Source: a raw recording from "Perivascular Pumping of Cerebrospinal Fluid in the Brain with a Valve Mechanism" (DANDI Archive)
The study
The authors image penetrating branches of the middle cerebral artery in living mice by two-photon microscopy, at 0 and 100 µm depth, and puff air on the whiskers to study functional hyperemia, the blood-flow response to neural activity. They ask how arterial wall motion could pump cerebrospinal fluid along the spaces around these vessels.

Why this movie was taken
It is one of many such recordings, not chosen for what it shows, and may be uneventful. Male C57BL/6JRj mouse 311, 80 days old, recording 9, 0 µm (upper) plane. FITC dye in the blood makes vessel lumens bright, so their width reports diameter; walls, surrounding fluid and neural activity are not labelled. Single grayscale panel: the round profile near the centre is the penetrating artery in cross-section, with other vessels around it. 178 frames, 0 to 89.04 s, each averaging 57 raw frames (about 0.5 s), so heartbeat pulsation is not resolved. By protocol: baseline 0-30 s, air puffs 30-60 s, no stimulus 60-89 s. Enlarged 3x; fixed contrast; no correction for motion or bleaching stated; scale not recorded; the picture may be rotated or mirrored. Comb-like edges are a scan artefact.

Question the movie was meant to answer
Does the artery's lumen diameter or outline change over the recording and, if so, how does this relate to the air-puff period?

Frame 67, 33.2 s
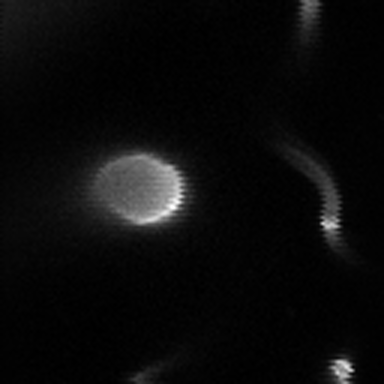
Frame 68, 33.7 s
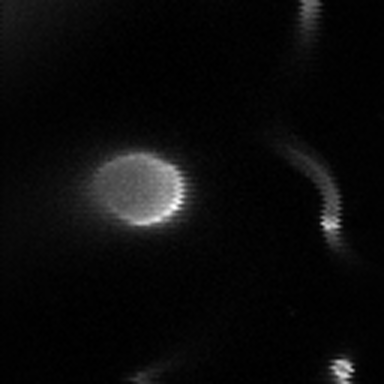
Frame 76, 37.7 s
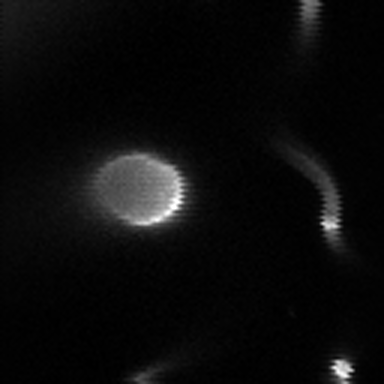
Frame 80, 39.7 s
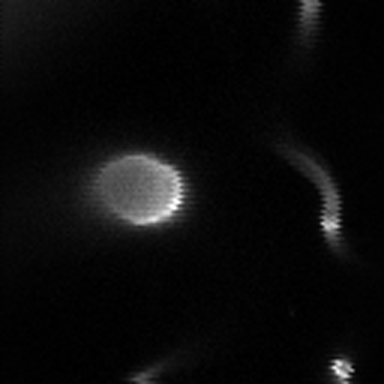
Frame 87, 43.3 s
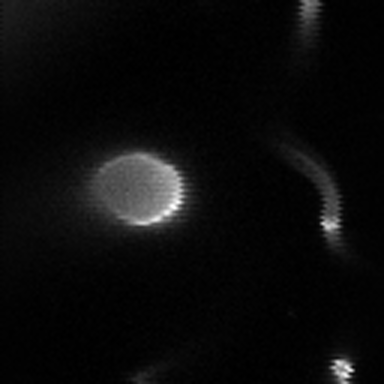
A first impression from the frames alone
Three separate dilations, unequally spaced, replace one sustained hyperemic plateau. The frames show the lumen widen about 7-9%, 5-8% and 7-9% above late baseline, starting near 32.5, 41.7 and 57.5 s. It falls to about 2-3% near 40.7 s and 1-1.5% near 54.8 s while the puffs nominally continue. Thirty seconds of baseline held no swing of this size, so stimulation may start or unmask episodic loss of smooth muscle tone. The gaps of about 10 and 15 s argue weakly against a fixed vasomotor rhythm. Separate puff groups, bouts of whisking, or arousal could each drive one episode. For perivascular pumping this matters, because three cycles move fluid back and forth more than one plateau would. The cause of the second and third episodes is inference.

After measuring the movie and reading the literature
A brain artery dilates three times during puffs
During a nominal 30-second air-puff period, a mouse brain artery widened and partly relaxed three separate times instead of staying wide; the first widening came at nearly the same moment in the four clear responders, whereas the later ones came at different moments, for reasons this recording cannot show.

What cannot be tested comes first: there is no puff log, no behaviour record and no stimulus-free recording, so the cause of the later dilations is open. The one substitute available, image motion before each onset, shows nothing (0 of 11 onsets).

The observation holds. The lumen widens, partly relaxes and widens again three times, from 32.5, 41.8 and 57.9 s, with diameter peaks of 8.4, 6.6 and 7.9% and troughs of 2.3 and 1.5%. All three peaks survive four detection settings, with none at baseline or after 66 s. Six edge definitions agree. The whole outline moves outward; strong artificial defocus yields at most 2.6% and brightness changes none. A nearby capillary is displaced in proportion (r = 0.90), although its middle bump in this movie is below a strict threshold. Half-second averaging cannot readily make such slow swings.

Repetition is limited. Of five other movies, one from the same mouse shows three clear episodes at 100 um and one shows three only marginally. Mouse 310 shows two, mouse 315 one weak early peak and mouse 307 none. Triple episodes are therefore known from one mouse of four. Mouse 311 rec4 also has a baseline swing, so spontaneous dilation is not always absent.

The timing is informative. The first episode starts within 0.7 s of the same time in five of six recordings, as an evoked response should, though about 2.5 s after nominal puff onset. The last varies by 7 s over four recordings. Intervals lengthen in three of three mouse 311 recordings, a weak argument against a steady rhythm.

Several explanations fit. Fluctuating cortical drive from whisking, fidgeting or arousal is a well-known cause of arterial dilation in awake mice and fits the scatter, but my motion test gave it no support and wakefulness is unconfirmed. A two-part response to 30 s of whisker puffs, with muscle-calcium falls at about 2.5 s and 20-30 s, is already published for penetrating arterioles (PMC9780254). It covers the first and last episodes in every recording that has them, leaving the middle one unexplained. Irregular puff delivery and released vasomotion remain possible.

The reader's 'episodic loss of smooth muscle tone' is plausible but no muscle was imaged, and the pumping consequence is unmeasured because no fluid is labelled.

The source paper (PMC10509587) is not readable here, so whether it plots this is unknown. The finding is real, ordinary in kind, and mainly a caution that single-trial hyperemia need not be a plateau.

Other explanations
1. Bimodal sustained hyperemia (early plus late component), about 27%. For: last onset is about 19-26 s after the first in 4 of 4 recordings that have one; mouse 310 is exactly two-peaked, and rec5 is two-peaked at 3 of 4 detection settings; PMC9780254 reports smooth-muscle calcium drops at about 2.5 s and between 20 and 30 s of a 30 s whisker stimulus. Against: does not give the robust middle episode of rec9 and rec4. 
2. Irregular puff trains, about 16%. For: only protocol timing is known, and the first onset is about 2.5 s after nominal start. Against: needs a different train in each recording. 
3. Stimulus-released vasomotion or delayed myogenic ringing, about 12%. For: intervals of roughly 8-16 s; PMC13138759 models ~0.1 Hz oscillation; rec4 has one baseline peak (14.1 s, prominence 3.9%). Against: intervals lengthen in 3 of 3 mouse 311 recordings (9.3/16.1, 10.9/14.8, 7.8/12.4 s; 1 in 8 by chance and one is marginal), no damping, no peaks after 66 s in 6 of 6 recordings. 
4. Focus, motion or brightness artefact, under 3%: excluded by blur and gain tests, all-round edge motion and tissue displacement. 
5. Puff-offset response for the last episode, about 2%: 4 of 4 last onsets precede 60 s, but by only 1.3-2.1 s in rec5 and rec9, and clock error is possible.

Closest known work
Nearest: PMC9780254 (opened, passages): 30 s whisker air puff, penetrating arterioles, awake mice, two-photon; same stimulus and vessel type; arteriole response bimodal, smooth-muscle calcium drops at ~2.5 s and 20-30 s. Differs: averages of many trials, later phase larger and progressive. Left as new here: a middle episode with near-relaxation on both sides (robust in 2 of 6 recordings, marginal in 1, all one mouse) and recording-to-recording scatter of later onsets. 
PMC8802326 (opened, passages): fidgeting, whisking and sleep drive vascular fluctuation; a methods guide, different protocol. 
PMC13138759 (opened, passages): delayed myogenic feedback gives ~0.1 Hz vasomotion, disrupted in the active state; theory. 
PMC9107702 (opened, passages): models how dilation waveform moves perivascular fluid and cites tissue displacement in vivo; no multi-episode response seen in the passages read. 
PMC7758506 (opened): 5 s puffs give mostly reliable dilation. 
PMC9010417 (opened): locomotion before or at stimulation enlarges responses. 
PMC7556878 (opened): locomotion dilates penetrating arterioles. 
PMC7441569, PMC9941497: search abstracts only, not opened.

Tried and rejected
Focus, gain and threshold artefacts. Duplicated frames. A common protocol-locked time for later episodes (fails). A fixed period (intervals lengthen). A movement sign before onsets (0 of 11 at p<0.1); capillary brightening at every onset (only 1); brightness outliers in rec4 and mouse 310 (none). False-peak control: the same detector finds baseline peaks in rec4 (14.1 s, at all 4 settings) and mouse 315 (14.6 s, at 3 of 4), so small peaks in mouse 315 are not counted; mouse 307 gives none anywhere. 
Averaging and excerpting: each frame averages 57 raw frames (0.5 s), which aliases or hides heartbeat but cannot make 5-10 s rises and falls unless aliased heartbeat or breathing were large; baseline of the same movie shows no such swing. It limits onset timing to about one frame, so the 0.7 s first-onset spread is near the limit, and it blurs brief movement. The movie covers raw frames 1-10146 of 10200, so selection cannot create the episodes. Fixed contrast and gamma were undone before measuring, and rim saturation is 0.4% of pixels.

